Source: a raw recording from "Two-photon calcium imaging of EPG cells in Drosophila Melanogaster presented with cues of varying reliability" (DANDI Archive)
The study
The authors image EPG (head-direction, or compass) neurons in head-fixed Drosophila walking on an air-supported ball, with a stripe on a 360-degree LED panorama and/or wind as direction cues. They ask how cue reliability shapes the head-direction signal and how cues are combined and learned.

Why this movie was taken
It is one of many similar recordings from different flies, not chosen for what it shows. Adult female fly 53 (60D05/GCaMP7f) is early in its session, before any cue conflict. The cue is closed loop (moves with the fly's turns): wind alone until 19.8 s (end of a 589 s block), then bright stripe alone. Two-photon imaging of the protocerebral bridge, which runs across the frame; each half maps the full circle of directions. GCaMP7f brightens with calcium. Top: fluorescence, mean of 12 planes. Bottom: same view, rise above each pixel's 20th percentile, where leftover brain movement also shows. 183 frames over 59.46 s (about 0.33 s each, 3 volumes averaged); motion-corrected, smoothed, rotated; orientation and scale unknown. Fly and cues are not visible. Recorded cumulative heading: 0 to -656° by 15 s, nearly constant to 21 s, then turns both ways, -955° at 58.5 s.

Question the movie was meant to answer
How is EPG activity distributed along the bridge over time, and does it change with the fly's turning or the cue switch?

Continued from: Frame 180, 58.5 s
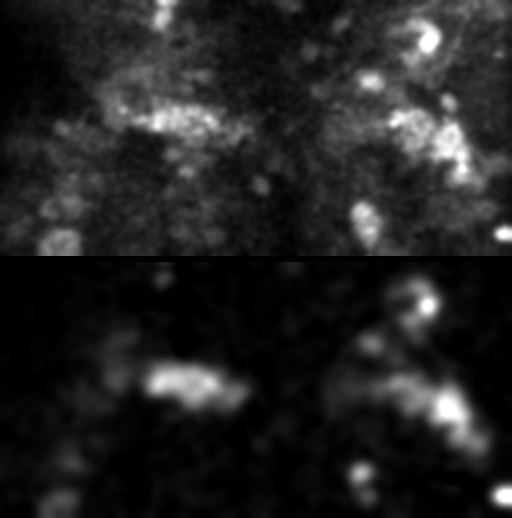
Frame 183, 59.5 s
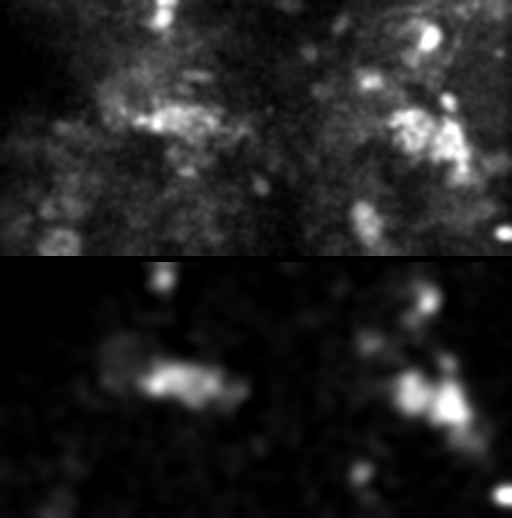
The EPG bump finishes its sweep, then steps slightly back and nearly holds as the recording ends. By 58.8 s the second half of the bridge has lost most of its trail toward the midline, leaving its peak in the outer arm. By 59.1 s the neighbouring inner glomerulus brightens sharply, and by 59.5 s the tip has faded. The copy briefly extends toward its outer arm at 59.1 s, and the net shift is probably under one glomerulus. A small counter-turn with the stripe following could cause this, as could drift. The two peaks are probably adjacent glomeruli within one bump.

The soma below the first half's outer end and the curved process beside the second half both go on fading while the bump is elsewhere, supporting heading tuning with slower clearance, though movement in depth remains possible.

Across the movie, one duplicated bump weakens after the cue switch, then recovers and moves under the stripe. Its position follows the recorded heading in a consistent sense and more closely than chance, but loosely, with stretches in which it slips against the fly's turns.

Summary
EPG neurons collect input around the ellipsoid body and send axons to bridge glomeruli, so each half of the bridge carries a copy of the compass (PMC9477501). In other work, recurrent excitation and inhibition maintain one bump, turning signals move it and cues anchor it. Here, paired calcium peaks stepped together along the two halves. Under wind, the bump followed the fly's first large turn nearly one-to-one by 4.6 s, nearly held until 8.5 s, then moved back and forth until 15 s without adding up to the fly's turning. It almost held from 15 to 19.9 s while the fly stopped turning, then, within half a second of the switch to the stripe, dimmed sharply and slid about 65-80° by 21.6 s. It stayed weak until about 26 s, regrew from a glomerulus that had stayed weakly active and swept again as the fly turned. A shift of about 125° came within 0.33 s at 32.3 s. Between 43.1 and 45.4 s the bump crossed the map's edge and came back, matching the fly's turn and return. Wide sweeps continued to the end.

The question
The movie answers much of it. Activity is one duplicated bump about two to three glomeruli wide, with wraparound clearest at 43.8 s. It does change with turning: the bump moves opposite in sign to the recorded heading, and their alignment over the movie is 0.55 on a scale of 0 to 1, above the 0.37 reached by 95% of reshuffled turn sequences. Four other flies in this dataset show the same sense, with alignments of about 0.4 to 0.85, so this fly tracks loosely. Heading is sampled only every 1.5 s, which hides brief turns. At the cue switch the bump weakens and slides without a recorded turn, but does not jump. The cause stays open: the other four flies did not lose their bumps at the same switch, and one lost most of its bump while nearly still under steady wind.

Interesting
First, the bump slid about 65-80° after the cue switch while heading was constant, and the average offset between bump and heading differs by a similar amount before and after. The stripe may have pulled the map to a new offset, or a weak bump may simply have drifted. Confidence is high for the slide and low for the cause, because the offset also wanders at other times. Repeated switches in the same still fly would test it.

Second, the compass sometimes slips. Between 52.5 and 57 s the fly turned about one and a half circles one way while the bump ended only about 40° away; from 9 to 10.5 s, under wind, it moved against the recorded turn. Confidence is moderate, since very fast laps could hide within averaged frames. Unaveraged volumes with continuous ball heading would test it.

Third, several compact spots beside the bridge follow the bump's arrival at particular headings but fade over about one to three seconds or longer, slower than the glomeruli. They are probably somata or neurites of heading-tuned EPG neurons. Confidence is moderate, as movement in depth could contribute; a structural marker in the same cells would test it.

